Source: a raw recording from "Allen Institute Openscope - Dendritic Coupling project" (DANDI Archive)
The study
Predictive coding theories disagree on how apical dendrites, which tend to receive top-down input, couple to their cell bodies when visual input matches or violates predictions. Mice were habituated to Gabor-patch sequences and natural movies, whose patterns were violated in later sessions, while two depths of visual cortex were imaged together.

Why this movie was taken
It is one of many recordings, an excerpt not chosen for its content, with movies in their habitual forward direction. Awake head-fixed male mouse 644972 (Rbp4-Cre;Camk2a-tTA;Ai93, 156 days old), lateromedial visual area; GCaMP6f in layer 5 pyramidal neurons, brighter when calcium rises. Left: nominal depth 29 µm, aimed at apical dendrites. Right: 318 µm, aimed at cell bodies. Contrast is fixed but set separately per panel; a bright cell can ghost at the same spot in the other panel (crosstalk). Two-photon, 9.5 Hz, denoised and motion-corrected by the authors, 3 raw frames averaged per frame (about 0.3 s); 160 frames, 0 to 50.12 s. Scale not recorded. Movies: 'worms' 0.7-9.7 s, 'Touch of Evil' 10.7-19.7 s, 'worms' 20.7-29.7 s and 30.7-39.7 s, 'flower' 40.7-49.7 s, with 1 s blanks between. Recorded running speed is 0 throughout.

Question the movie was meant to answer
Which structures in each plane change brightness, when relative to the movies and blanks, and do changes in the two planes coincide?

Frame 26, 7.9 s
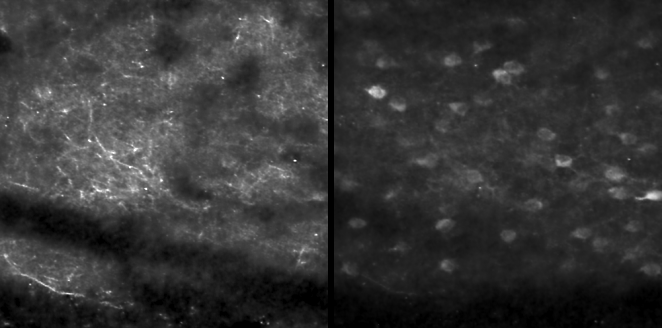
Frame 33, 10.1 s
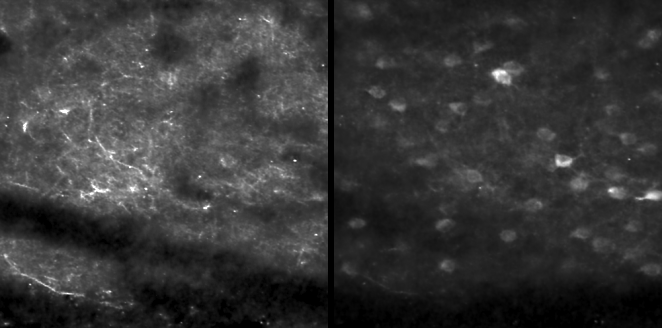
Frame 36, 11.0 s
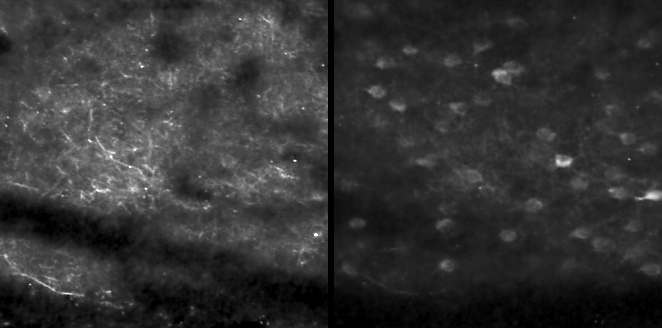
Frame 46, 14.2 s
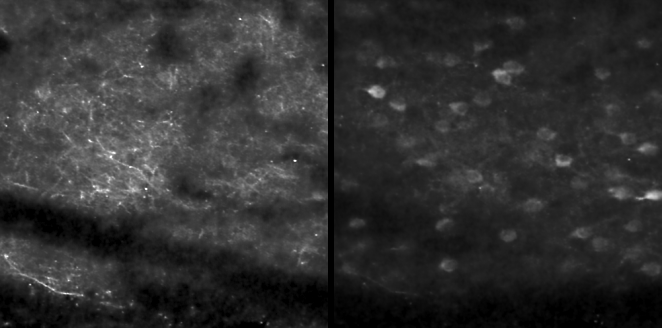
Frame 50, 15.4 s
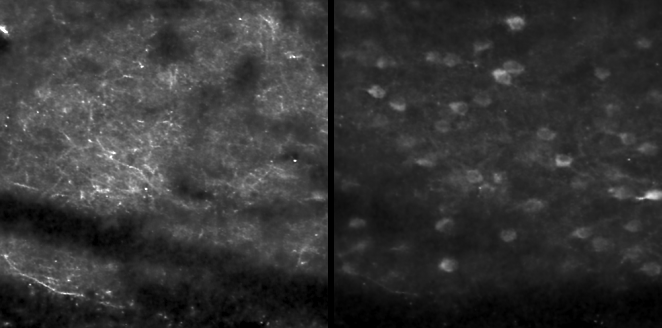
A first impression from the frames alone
One neuron fires four times about 4-5 s apart across three clips, then falls silent. The notes treat these transients separately, but the contact sheets put them at the same soma: high at 7.6-7.9 s, 12.0 s, about 17.0 s and about 22 s, with slow falls between. Peak spacing is about 4-5 s and runs through a change from 'worms' to 'Touch of Evil' and back. The events fall about 7 s into the first 'worms' but about 1.4 s into the second, and the third 'worms' and 'flower' bring no comparable event; from about 26 s the cell is a dim ring in the sampled frames. That fits poorly with scene locking. Inference: a slow intrinsic or network rhythm, a lapsing internal state, or adaptation. Four events can look regular by chance, and slow axial drift could hide some of the later activity.

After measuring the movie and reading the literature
A neuron fires in bouts shared with others
A nerve cell in a mouse's visual cortex lit up four times about five seconds apart and then went quiet; in recordings two days earlier and six days later it was again active in one bout and otherwise quiet, and the same three sites elsewhere in the field tended to light up with it, which speaks against a private clock in the cell, while the cause and the five-second spacing remain unproven.

What starts and stops this activity cannot be tested here: the full session, pupil, face video and undenoised frames are missing.

One layer 5 neuron in the lateromedial visual area, at row 91, column 40 of the deep panel, produced four large calcium transients in a still mouse. They began at 7.1, 11.6, 17.0 and 21.5 s, and from about 26 s to the end there were none. The observation is right. Residual shift never exceeded 0.21 px, and the silent soma remained a sharp ring beside an unchanged neighbour.

The first reader offered an intrinsic or network rhythm, a lapsing state, or adaptation. Two other movies of this mouse contain the same cell. Two days earlier it was silent for 30 s, fired twice 4.9 s apart, then stopped; six days later it fired in one broad bout, then was silent for 40 s. One bout and long silence therefore appear in 3 of 3 excerpts.

The bouts are shared. Three sites 100-200 px away, chosen on this movie alone, follow the cell in the two held-out movies at r=0.77 and 0.85, where shifted traces never exceed 0.41. The result survives removal of background and of slow trends, and among 34 ROIs put through the same procedure this cell ranks first (median 0.26). But the match is loose: the partners peak with 5, 4 and 4 of its 7 events, and none has a detected peak with the first event on either of the two earlier days. One partner is a clear soma, two are dim or diffuse. A shared on-off drive fits better than a private clock or adaptation. Whether that drive is an internal state, a small movement or the screen is inference.

Scene locking fits poorly. The first two 'worms' clips give opposite timing, the third gives nothing, and an immediate repeat of 'Touch of Evil' on day 154 gave no event. Yet all seven onsets fall 0.84-1.64 s after a clip start or its 5 s mark (P=0.048, period chosen afterwards), so unreliable clip timing is not excluded.

The 5 s rhythm is unproven. Four intervals average 4.83 s (CV 0.09). That is unlikely for a Poisson train (P=0.0007) but only modestly so with a 3 s minimum gap (P=0.04), for a cell picked for its regularity. Day 162 shows no such peak, and only 1 of 9 partner traces does. Frame averaging cannot create the spacing; denoising might inflate slow co-activity, and short excerpts exaggerate silence.

No paper on this dataset was found. Layer 2/3 ensembles lasting weeks are known (PMC8376248). What remains is one layer 5 example in one mouse.

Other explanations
1) Single-cell intrinsic rhythm of about 5 s, about 8%. For: four pooled within-bout intervals from two days, 4.83 +/- 0.43 s, CV 0.09, Poisson P=0.0007; autocorrelation peaks at 4.7 s (0.53) and 5.0 s (0.39). Against: P=0.04 with a 3 s dead time; no such peak on day 162; distant sites are co-active.
2) Shared rhythm near 0.2 Hz, about 8%. For: one partner soma has an autocorrelation peak at 4.4 s in the main movie. Against: a peak near 5 s appears in only 1 of 9 partner traces (3 partners x 3 movies).
3) Clip- or scene-driven drive with unreliable gain, about 20%. For: all 7 onsets fall 0.84-1.64 s after a clip start or after its 5 s mark (mod-5 s vector 0.93, shift P=0.048, period chosen after seeing the data); Touch of Evil brings two events on both day 156 and day 154. Against: those two Touch of Evil traces correlate only 0.25; its immediate repeat on day 154 has no event; worms 1 and 2 correlate -0.44; worms 3 is silent. Few repeats, so not excluded.
4) Chance accounts for the 5 s spacing (not for the shared bouts), about 50%.
5) Unseen fidgets or arousal as the source of the shared drive: a sub-case of the main account; untested. Running is zero.
6) Focus drift, bleaching, crosstalk between planes or repeated frames, under 3%.
7) Adaptation, about 5%: event 4 is nearly as large as events 2 and 3 and larger than event 1; the partners also fall quiet after about 26 s.
Rivals overlap, so these do not sum to 100%.

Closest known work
Nearest: PMC8376248 (opened, passages). Co-active ensembles of layer 2/3 pyramidal cells in mouse visual cortex, spontaneous and evoked, partly preserved up to 46 days. Same: co-active membership lasting days. Differs: layer 2/3, static screen and gratings; no multi-second pacing in the passages read. Left as new: an example in layer 5 of LM during movies (1 cell, 3 sites, 1 mouse), and the unproven 5 s spacing.
PMC8397750 (opened, passages): V1 layer 2/3 natural-movie responses are sparse episodes, stable in timing but variable in gain across trials and weeks. Same: events can fail on repeats. Differs: timing there is locked to the movie.
PMC6974354 (opened, passages): V1 layer 5 soma and tuft transients strongly coupled in darkness and with visual stimulation. Differs: concerns compartments of one cell.
PMC10860604 (opened, no match): related OpenScope study of pattern violations in somata and dendrites.
PMC4908144 (not opened, abstract opening): rhythmic bursting without synaptic input in layer 6b slices. Differs: layer and preparation.
PMC6198276 (not opened, abstract opening): review of infraslow oscillation and brain sub-states; a class-level resemblance.

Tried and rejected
Focus loss at 25 s: not supported. Repeated or spliced frames: none, minimum frame difference 1.36. Superficial signal as dendrite: the main match is a soma-shaped ghost; small patches elsewhere correlate with the cell, the largest 17 px at (196,62) with r=0.73, and were not followed up. Fixed scene locking: poor within and across days, with few repeats. Global brightness: weak (0.22 deep, 0.30 superficial), and removing it changes little. Shared 5 s pacing: 1 of 9 partner traces. Partners D and E: not consistent across days. An all-cells onset count does not single out this cell's events: 1, 3, 6, 2 against 2.2 expected in the main movie, 0 and 2 against 1.0 on day 154, 7 against 2.5 on day 162. Clip-phase clustering: kept only as a post hoc lead. Not run: full session, pupil, whisking, undenoised frames.

